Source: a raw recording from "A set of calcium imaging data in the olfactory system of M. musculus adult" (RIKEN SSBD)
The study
In vivo two-photon GCaMP imaging at several stages of the adult mouse olfactory system (sensory neuron cell bodies, their axon terminals in glomeruli, mitral/tufted cells), comparing activity during nasal airflow and during odors.

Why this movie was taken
It is one of a series of repeated trials at airflow rates 100, 200 and 300 (probably mL/min); this is rate 100, field posterior1, trial 4. It was not chosen for what it shows and may be uneventful. It films olfactory sensory neuron axon terminals in olfactory bulb glomeruli; GCaMP (variant not recorded) brightens when calcium rises. Both panels show the same 509 x 509 µm field, 1.99 µm per pixel. Left: fluorescence, fixed contrast. Right: dF/F against the mean of 0-9 s, blurred by 4 µm; black no change, red +12%, yellow +32%, white +60% or more, blue -10%, cyan -20%. 104 frames, 0.429 s apart, 0.0 to 44.2 s, 3-frame running mean. Airflow times are not recorded; onset near 13 s is only inferred from other trials, and the end is unknown. No motion or bleaching correction; single sniffs cannot be resolved and fast flicker or banding may be aliasing.

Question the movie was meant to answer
Does calcium in these axon terminals change during nasal airflow at this rate, and if so where and when?

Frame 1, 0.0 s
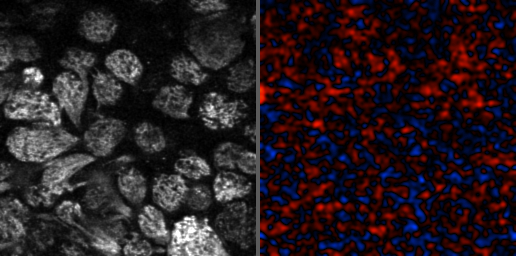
Olfactory sensory neurons in the nose send their axons to the surface of the olfactory bulb, where axons from neurons sharing one odorant receptor converge into glomeruli. Here the GCaMP-filled terminals form some thirty such glomeruli, mostly 60-100 µm across. Their mottled interiors probably reflect axon branches weaving around unlabelled mitral, tufted and periglomerular dendrites, and the dark surrounds are probably periglomerular cells and other unlabelled tissue. Toward the lower left, streaked axon bundles taper into several glomeruli, as expected near the nerve layer.

When sensory neurons fire, calcium enters their terminals and triggers glutamate release onto those dendrites, so GCaMP reports presynaptic input, glomerulus by glomerulus. In other work, many of these neurons respond to air pressure as well as odor, through the same cAMP cascade (PMC12506969), and airflow drives sensory axons in about half of glomeruli (PMC13116878). This trial asks whether airflow at rate 100 is enough to drive them, and in which glomeruli.

For now the terminals appear to be at rest: dF/F is a fine mix of small rises and falls that does not follow glomerular outlines, apart from a slight excess of about 1% across the upper field. The bright glomeruli are not necessarily active, since indicator level, axon density, depth and resting calcium all set raw brightness.

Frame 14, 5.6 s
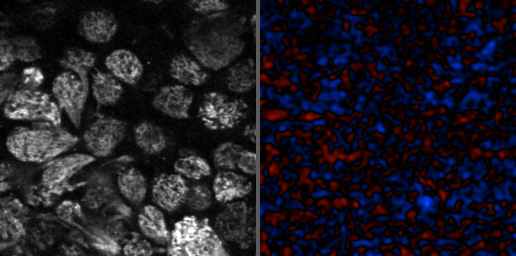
The sensory axon terminals stay at rest through these 5.6 s, with no glomerulus rising or falling as a unit. The slight excess of positive dF/F across the upper field at 0.0 s is gone by 0.9 s. It crossed many glomeruli at once, so it was probably a small brightness or position offset rather than firing.

Near the round glomeruli at lower right, brief spots appear and vanish, each smaller than a glomerulus and sometimes at its edge. Axons sharing a receptor should raise calcium across much of their glomerulus, so these are more likely noise or slight movement, as are the faint horizontal bands.

A flat trace does not mean silent axons. In other work, sensory neurons fire spontaneously and can follow breathing; unsynchronised firing averaged over thousands of axons would give steady calcium, and the frame averaging would blunt sniff-locked swings. This is still within the baseline window, before the inferred airflow onset.

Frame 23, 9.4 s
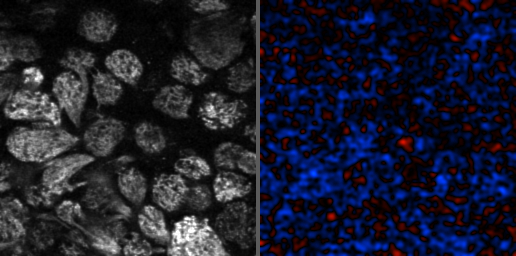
The sensory axon terminals remain near rest, and no glomerulus brightens or dims as a unit. The nearest to a local signal is a small rise inside the small round glomerulus near the centre, averaging about 6% with a peak near 11%, which builds from about 7.7 s and is still there at 9.4 s. It covers only a fraction of that glomerulus and lies beside a fall of similar size toward the opposite edge, a pairing better explained by slight tissue movement than by firing. A few axons active on their own cannot be ruled out.

At 9.4 s dF/F turns mildly negative over much of the field, most clearly in the middle and lower left. This dip of 1-4% includes nearly all glomeruli there, so it is probably a small focus or brightness change rather than calcium falling in particular receptor populations.

The baseline window has just closed, with the inferred airflow onset still ahead; this shows how large a change can be without reporting input.

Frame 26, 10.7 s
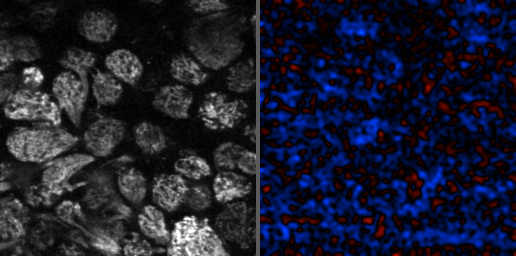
The sensory axon terminals still show no activation. A shallow dip deepens to about 2% across the field at 9.9 s and then eases, leaving most glomeruli 1-4% below baseline at 10.7 s. It shows most clearly over the round glomerulus near the top, part of the oval one below and to its right, and the round one left of centre.

The dip loosely follows glomerular outlines because bright terminals show it more strongly than dark gaps, where detector offset dilutes any percentage change. Since terminals carrying many different receptors sink at the same moment, a small shared brightness or focus change explains it better than a lull in firing, although breathing-driven input falling in many axons together could look alike.

The small rise in the central glomerulus shrinks by 9.9 s and is gone by 10.3 s without spreading, so it was not the start of input to the whole glomerulus. The inferred airflow onset is still about 2 s away.

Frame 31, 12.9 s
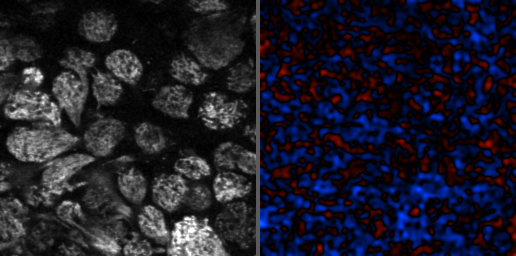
The sensory axon terminals show no sign of airflow-driven input up to 12.9 s, just as the inferred onset arrives. No glomerulus rises as a unit; the weak positive patches in the upper left run through glomeruli and gaps alike.

The shared shallow dip mostly recovers. The top glomerulus is back near baseline by 12.9 s, and the one left of centre and the oval one regain about half of their loss by 12.4 s. A round and an elongated glomerulus at lower right and the one at the lower-left edge still sit about 3-4% down at 12.9 s. Receptor populations drifting independently in spontaneous firing could leave such a remainder, but the differences are only a few percent, so local tissue movement or noise could produce them too.

Absence of a rise here says little yet about sensitivity to airflow: air must reach the epithelium, and the cAMP cascade, axonal spikes and GCaMP each add delay.

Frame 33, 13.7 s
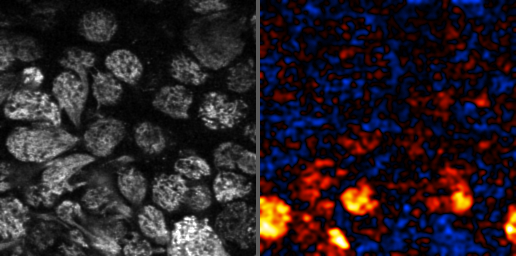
The sensory axons feeding a few glomeruli have begun firing strongly enough to load their terminals with calcium. At 13.3 s, GCaMP is up by roughly 5-15% on average in glomeruli at the lower left and right edges, a dim round one at lower left and a small elongated one beside the axon bundles, which leads. By 13.7 s these average about 25-40%, with patches near 60%, joined by a dim glomerulus at lower right. The rises fill glomerular outlines without matching falls at their edges, as receptor-matched input should and tissue movement should not.

Weaker rises also appear in the tapered glomerulus at lower left, the round one left of centre and a few at right. Most upper glomeruli and the brightest one at the bottom do not join, so input is selective and does not track resting brightness.

The timing fits the inferred airflow onset, though the running mean blurs the exact start. Pressure sensing or odor traces in the air, probably through cAMP signalling, could drive this; a spontaneous change in breathing is less likely, because repeat trials of this field respond at the same time.

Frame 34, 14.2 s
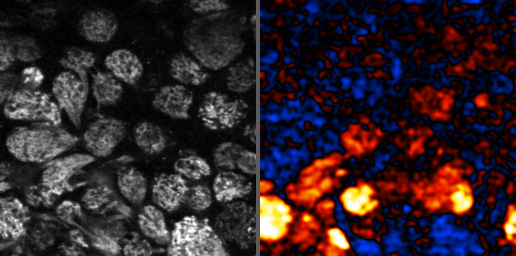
Sensory input is strengthening in the glomeruli that responded first and becoming clear in a second, weaker group. The lower-left edge glomerulus, the dim round one, the small elongated one and the dim one at lower right now average GCaMP rises of about 40-55%, with parts above 60%, so calcium is still entering their terminals faster than it is cleared. The tapered glomerulus at lower left, the round one left of centre and the large round one at lower right climb to about 10% on average, with patches near 15-20%. Rises of about 5% now outline the small central glomerulus and one above and to its right.

This second group is not necessarily later to fire: a weak response crosses the noise later, and the three-frame mean spreads even a sudden step over about a second. The graded amplitudes probably reflect how strongly each receptor's neurons are driven by airflow or trace odor.

The upper glomeruli mostly stay flat. Weak falls over the large teardrop glomerulus at left and the brightest one at the bottom could be reduced spontaneous firing or presynaptic inhibition, but a slight focus shift is equally plausible.

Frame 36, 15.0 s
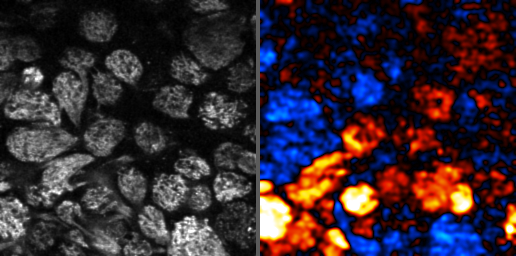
Sensory input peaks in the first responders while the second group is still growing. The lower-left edge and dim round glomeruli top out near 50% at about 14.6 s, and the small elongated one has already slipped from about 53% to 42% by 15.0 s, so calcium clearance now exceeds entry there, perhaps as its neurons adapt. The tapered glomerulus at lower left and the round one left of centre climb further, reaching about 30-40% in places, the large round one at lower right reaches about 16%, and a rise near 8% fills the pear-shaped glomerulus right of the axon bundles. A small patch of terminals at the left margin, just above the lower-left edge glomerulus, climbs to nearly 40%. The large dim glomerulus at upper right joins weakly, so the upper field is not wholly unresponsive.

The falls deepen over successive frames to roughly 6-9% and follow glomeruli more closely: the teardrop one at left, its neighbour above, a round one above the left-of-centre responder, and the brightest at the bottom. They lag the rises by about a second, as would be expected if resting firing dropped and calcium drained slowly, or if presynaptic inhibition built up behind the input. A slow focus shift still cannot be excluded.

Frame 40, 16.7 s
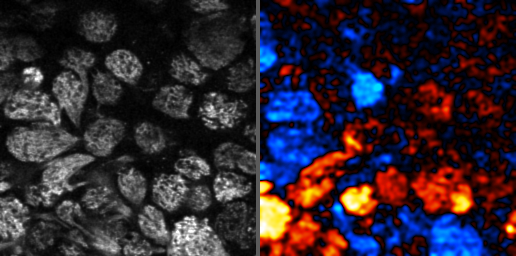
Sensory input is now waning in most responding glomeruli, while a few keep their own time course. GCaMP in the small elongated glomerulus drops from about 40% to roughly 15%; the dim round one and the lower-left edge one ease more slowly, to about 35% and 42%. The left-of-centre responder fades to a strip along one edge, perhaps a subset of its axons, and the weak upper-right rise nearly disappears. The pear-shaped glomerulus instead strengthens slightly to about 10% and fills evenly.

Calcium clearance therefore probably exceeds entry in most activated terminals. Receptor-cell adaptation, through calcium feedback on the cAMP cascade, or presynaptic inhibition by periglomerular cells could cause this; whether airflow continues is unknown.

The round glomerulus above the left-of-centre responder deepens to about -16%, filling its outline. Such divergent courses argue against uniform dimming and favour reduced baseline input there, though local focus drift could still contribute.

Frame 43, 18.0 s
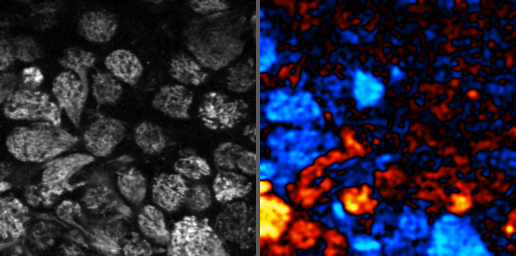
Sensory input keeps waning in the activated glomeruli, while several others sink further below baseline. GCaMP in the dim round glomerulus at lower left falls from about 35% to 20% over 1.3 s; the lower-left edge one fades from about 42% to 31% and stays highest among the large responders. The pear-shaped glomerulus loses half of its late rise, and the weak one right of centre nearly vanishes, so calcium clearance now exceeds entry even in the late risers. The smooth decay fits declining spike input, but part of it is GCaMP's own slow unbinding.

The brightest bottom glomerulus deepens to about -15%, and the oval one beside it now joins at about -10%. With the round one above the left-of-centre responder near -17%, this fits sustained reduced firing or presynaptic inhibition.

The remaining rise along the tapered glomerulus's upper edge runs on toward the left-of-centre responder, crossing their boundary. Sideways movement of a few tenths of a micrometre is too small to produce it alone, so it may reflect still-active axons in a band shared by the two outlines, or a local depth shift.

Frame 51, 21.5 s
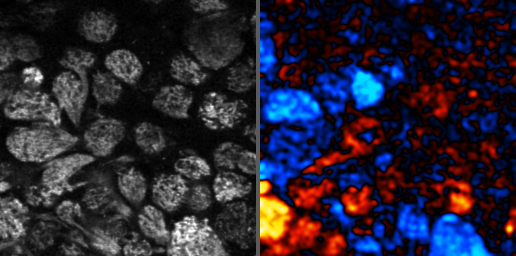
Sensory input has stopped falling steeply and settles onto a plateau at a different level in each glomerulus. GCaMP in the dim round glomerulus at lower left drops to about 12% by 19.3 s and then holds near 10%, as do the small elongated and right-edge ones near 8-9%, while the lower-left edge glomerulus stays near 30% and the dim one at lower right near 15%. Such persistence outlasts the decay expected of most GCaMPs, so spikes probably still replenish terminal calcium there, as in partly adapted neurons under a lasting stimulus. Slow baseline drift could mimic some of the smallest.

The round glomerulus right of centre regains a weak rise of about 5% from 19.3 s, so its input may fluctuate rather than simply end.

The falls also diverge: the teardrop glomerulus recovers to about -5%, its upper neighbour stays near -14%, and the round one above the left-of-centre responder near -18%. Glomerulus-specific reductions in input remain plausible. The strip across the tapered glomerulus's edge persists weakly, more than sideways tissue movement would give, so a few active axons or a depth shift may sustain it.

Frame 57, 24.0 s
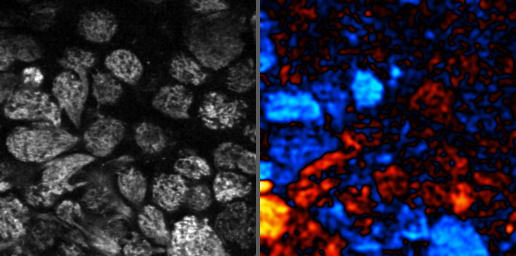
The sensory axons that still carry input begin to lose it together, about 10 s after the response began. The plateau holds to about 22.7 s, with GCaMP near 30% in the lower-left edge glomerulus, 15% in the dim one at lower right and 9-11% in the dim round, small elongated and right-edge ones. By 24.0 s the small elongated and right-edge ones are near 3%, the dim round one near 5% and the lower-left edge one at about 23% and dropping; the dim one at lower right has only started to slip.

These populations had adapted to very different levels, yet they turn down within about a second of each other. That points to a shared drive being withdrawn, so airflow probably ends near 23 s; adaptation or presynaptic inhibition would be expected to act at separate times. The stop time is not recorded, and clearance differing between terminals can explain the small lags.

The falls have not yet begun to recover: the round glomerulus above the left-of-centre responder stays near -17% and the teardrop's upper neighbour near -15%. The pear-shaped glomerulus and the one right of centre keep weak rises of about 3-5%, too small to separate from drift.

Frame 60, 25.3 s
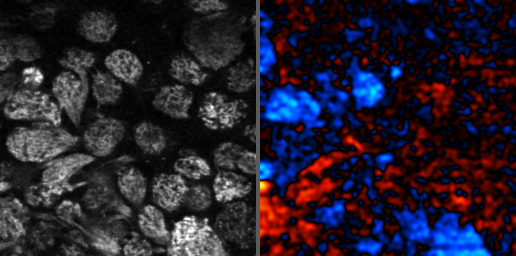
The sensory axons continue their joint loss of drive, and only the two slowest glomeruli still carry much signal. GCaMP in the lower-left edge glomerulus falls from about 23% to 9% within 1.3 s and the dim one at lower right from about 14% to 6%, while the dim round, small elongated and right-edge ones are already at 0-2%. Such a quick drop after a long hold suggests that spiking has largely stopped, leaving clearance and indicator unbinding to set the pace.

The falls now begin to ease: the round glomerulus above the left-of-centre responder rises from about -17% to -13%, the teardrop's upper neighbour from -15% to -12%, and the teardrop nears baseline. Rises and falls relaxing within about a second of each other fit airflow ending and removing both the excitation and whatever lowered calcium in the other terminals. The tapered glomerulus's strip hardly changes, so it does not follow the same time course.

The pear-shaped glomerulus's weak rise, only 3-4%, merges from 24.9 s into a slight increase crossing glomeruli and gaps at lower right, probably a brightness or focus offset rather than returning input.

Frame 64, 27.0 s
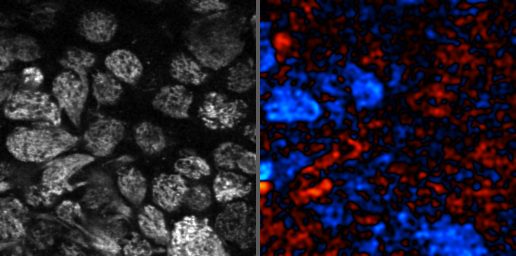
The sensory axons that carried the strongest response are returning to rest. GCaMP in the lower-left edge glomerulus slides from about 9% to 2% and becomes patchy, more slowly than its earlier drop, while the dim glomerulus at lower right falls to about 3%, close to the noise. With little spiking left, calcium clearance and indicator unbinding probably set this tail. The small patch at the left margin lags behind, still near 15%.

The falls ease as well: the teardrop's upper neighbour, the round glomerulus above the left-of-centre responder and the brightest bottom one are now near -8 to -10%. This continued joint relaxation fits a lifted stimulus; recovery slower than the responders' decay suggests that refilling of resting calcium, or release from inhibition, takes several seconds.

The tapered glomerulus keeps patches of about 15% along its lower edge as its upper strip thins. Lingering input to part of it or a depth shift could explain this; the tissue's sideways movement is too small. A compact rise of about 5% appears at upper left from 26.2 s and becomes rounder; being smaller than most glomeruli and next to a fall, it is not yet convincing new input.

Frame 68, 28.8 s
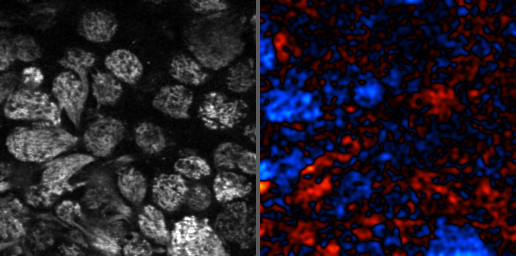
The sensory axons that responded most strongly are now at rest. GCaMP in the lower-left edge glomerulus sinks into scattered patches within 1-2% of baseline, so its airflow-period spiking has probably ended and the extra terminal calcium has been cleared.

The round glomerulus right of centre instead edges up from about 3% to 5%, filling in gradually from 27.5 s and mostly within its outline. Its neurons may be receiving weak, fluctuating input, but slow focus drift can make a change this small. The patchy rise at lower right crosses glomeruli and gaps, so it is less likely to be firing.

The falls keep easing: the round glomerulus above the left-of-centre responder shrinks to about -6%, the bottom one to about -6%, and the teardrop's upper neighbour to about -8%, becoming patchier. All three recover slowly, well after the strong inputs have gone.

The tapered glomerulus's edge strip strengthens slightly beside a shallow fall along the teardrop's lower margin. The pairing hints at a small tissue shift, but sideways movement alone would give only about 1% there. The upper-left rise stays weak, near 5%.

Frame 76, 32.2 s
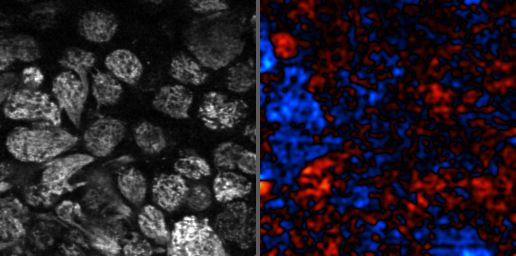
The sensory axons that responded strongly to the inferred airflow stay at rest, and those that lay below baseline continue to recover. In the round glomerulus above the left-of-centre responder, the fall shrinks to about -3% and breaks up from about 30.0 s, and the brightest bottom glomerulus eases to about -4%. The teardrop's upper neighbour stays near -7%. Return of spontaneous firing or relief of presynaptic inhibition could explain recovery at such different rates, but focus drift could too.

The tapered glomerulus's rise weakens around 30.0-30.9 s and then strengthens again, while a shallow fall re-forms across the teardrop beside it. That opposite pairing suggests a small local tissue shift, though one larger or deeper than the slight sideways movement of the field as a whole.

The upper-left rise persists throughout and becomes compact and round at about 7%, over a dim glomerulus there. Weak late input is possible, but the steady fall beside it could equally mean shifted tissue. The right-of-centre glomerulus's weak rise does not grow, so its input, if real, is not building.

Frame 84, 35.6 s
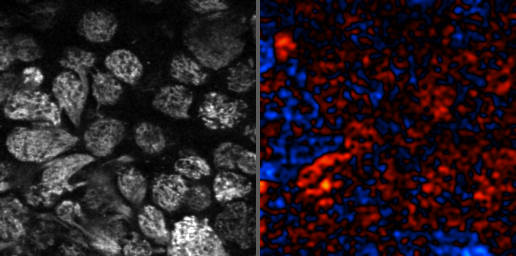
The sensory axons show no second airflow-like response; baseline shifts only weakly across the field. A shallow fall persists in the bright glomeruli at left to about 33.9 s, then gives way to a mild rise of about 1% in many glomeruli by 35.2 s. This swing involves glomeruli of many kinds together, so slight focus or brightness change probably explains most of it.

Within that rise, the left-of-centre responder reaches about 3-4% at 35.2-35.6 s over much of its outline, and the glomerulus right of centre holds a weak, patchy 5%. Renewed low-level firing is possible in both, but the strongest earlier responders do not rejoin.

The teardrop's upper neighbour holds its fall near -7% to about 33.9 s, then recovers to about -3%, perhaps as baseline input returns, although the same offset would lift it. The tapered glomerulus's strip sharpens along its edge beside the teardrop's remaining fall, consistent with a small local tissue shift or a few active axons. The bottom glomerulus stays slightly below baseline.

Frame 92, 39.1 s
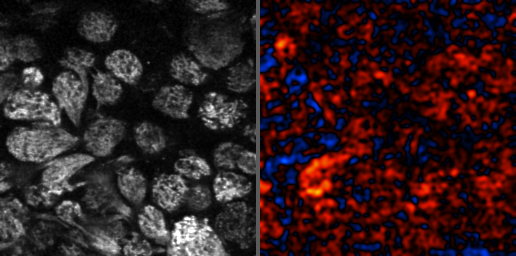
The sensory axons give no new airflow-like response; the remaining falls relax as a weak rise of about 2-3% spreads over glomeruli across the field. The teardrop's upper neighbour loses its fall by about 38 s and the brightest bottom glomerulus is near baseline by 39.1 s, about 15 s after the strong inputs switched off. Spontaneous input may be returning in both, but so broad a rise suggests that focus or brightness drift contributes.

The right-of-centre glomerulus keeps a rounded rise of about 5% from 36.0 to 37.8 s, the best candidate for weak renewed firing, before similar rises surround it. The left-of-centre responder stays faintly raised, while the earliest strong responders do not rejoin.

In the tapered glomerulus, the rise curves around its margins, averaging about 10% and reaching about 25% near the lower edge, while the teardrop's fall narrows to its border. The rise grows as its neighbour's fall shrinks, which a sideways shift should not do; a depth shift or some real input fits better. The weak interior still argues against uniform drive.

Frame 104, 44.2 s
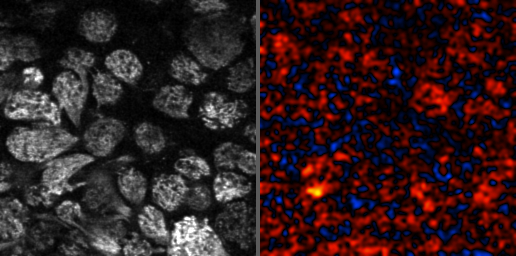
The sensory axons end the trial near rest, with the early strong responders still showing no renewed airflow-like input. The weak rise across glomeruli levels off at about 2-3%, and the right-of-centre glomerulus ends about 6% up across much of its outline; weak low-level firing there is possible. The left-of-centre responder's faint rise, clearest in its upper half at 41.6-42.5 s, sinks into noise. The bottom glomerulus hovers within about 2% of baseline.

The tapered glomerulus's upper strip breaks up while the teardrop beside it has already returned to baseline, so the strip no longer has a matching fall. Its lower-edge spot stays near 25-30% at its peak and compact, so a local depth shift or a few active axons remain possible.

Overall, input rose selectively from 13.3 s, mainly in lower-left and lower-right glomeruli, settled onto a plateau, and turned off together from about 23 s, with the last strong signal gone by 27 s. This fits some 10 s of airflow driving particular receptor populations, although without recorded airflow times odor traces or altered breathing cannot be excluded.

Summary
Olfactory sensory neurons sharing one odorant receptor converge on glomeruli. Their spikes admit calcium into axon terminals and trigger glutamate release, so GCaMP reports presynaptic input. From 0 to 12.9 s no glomerulus activated as a unit. At 13.3-13.7 s, calcium rose in a lower-left edge glomerulus, a dim round one and a small elongated one near the axon bundles, a dim one at lower right and one at the right edge, peaking at about 30-55% on average by 14.6 s. Weaker rises joined by 15.0 s, while most upper glomeruli stayed flat. The responders then decayed to separate plateaus: about 30% in the lower-left edge glomerulus, 15% in the lower-right one and near 10% in the others. From about 23 s all turned down within about a second or two of each other, reaching rest by 27-28.8 s. Other glomeruli fell below baseline from about 14-15 s, lagging the rises, to between -10% and -18% by about 18-21 s; they began recovering near 24.5 s and took up to 15 s. Later changes of a few percent are not secure responses.

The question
Yes, in a selected set of glomeruli. The frame at 13.7 s shows rises filling a few glomeruli, mainly in the lower field, against flat dF/F before 13.3 s; the plateau around 21 s shows weaker but lasting input, and the frames from 23.2 to 25.3 s show it switching off. Together these suggest about 10 s of airflow. The same glomeruli rose and fell at the same times in the three other trials at this rate, weakest in trial 1 for the falls, and in single trials at rates 200 and 300 nearly all responders held higher plateaus. What drives the neurons stays open: airflow times are unrecorded, and pressure sensing cannot be separated from odor traces in the air. Changes of about 5% or less, and the tapered glomerulus's persistent spot at 44.2 s, are not secure responses.

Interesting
1. Some terminals fell below baseline while others rose. The round glomerulus above the left-of-centre responder filled its outline at 18.0 s, about 1.5 s behind the rises, and the falls recurred in other trials. Sideways tissue movement was only a few tenths of a micrometre, too little to cause them. Reduced spontaneous firing, GABA-B or D2 presynaptic inhibition (known at these terminals, PMC7304284), a local blood-volume change or a repeatable depth shift remain. Confident in the glomerular pattern, unsure of the cause. Test with a calcium-insensitive reference label and local receptor blockers.

2. Responders decayed to different plateaus, then stopped together. The small elongated glomerulus kept about a sixth of its peak and the lower-left edge one more than half. In the rate 300 trial both stayed near the display ceiling, so fading depends on drive and is not a fixed adaptation; indicator saturation could hide some decay there. Weak sustained drive after an onset burst, trace odor in the first air, or presynaptic inhibition are possible. Test with repeated timed steps, recording the same neurons' cell bodies in the epithelium.

3. Strong responders lay mainly in the lower field, and several were dim at rest, whereas the brightest glomerulus fell. This could reflect receptor domains, or low resting calcium leaving more indicator range; dividing by a low baseline also favours dim terminals, though the unsubtracted detector offset works the other way. Low confidence from one field. Test by mapping across animals, identifying receptors and measuring resting calcium with a ratiometric or lifetime indicator.

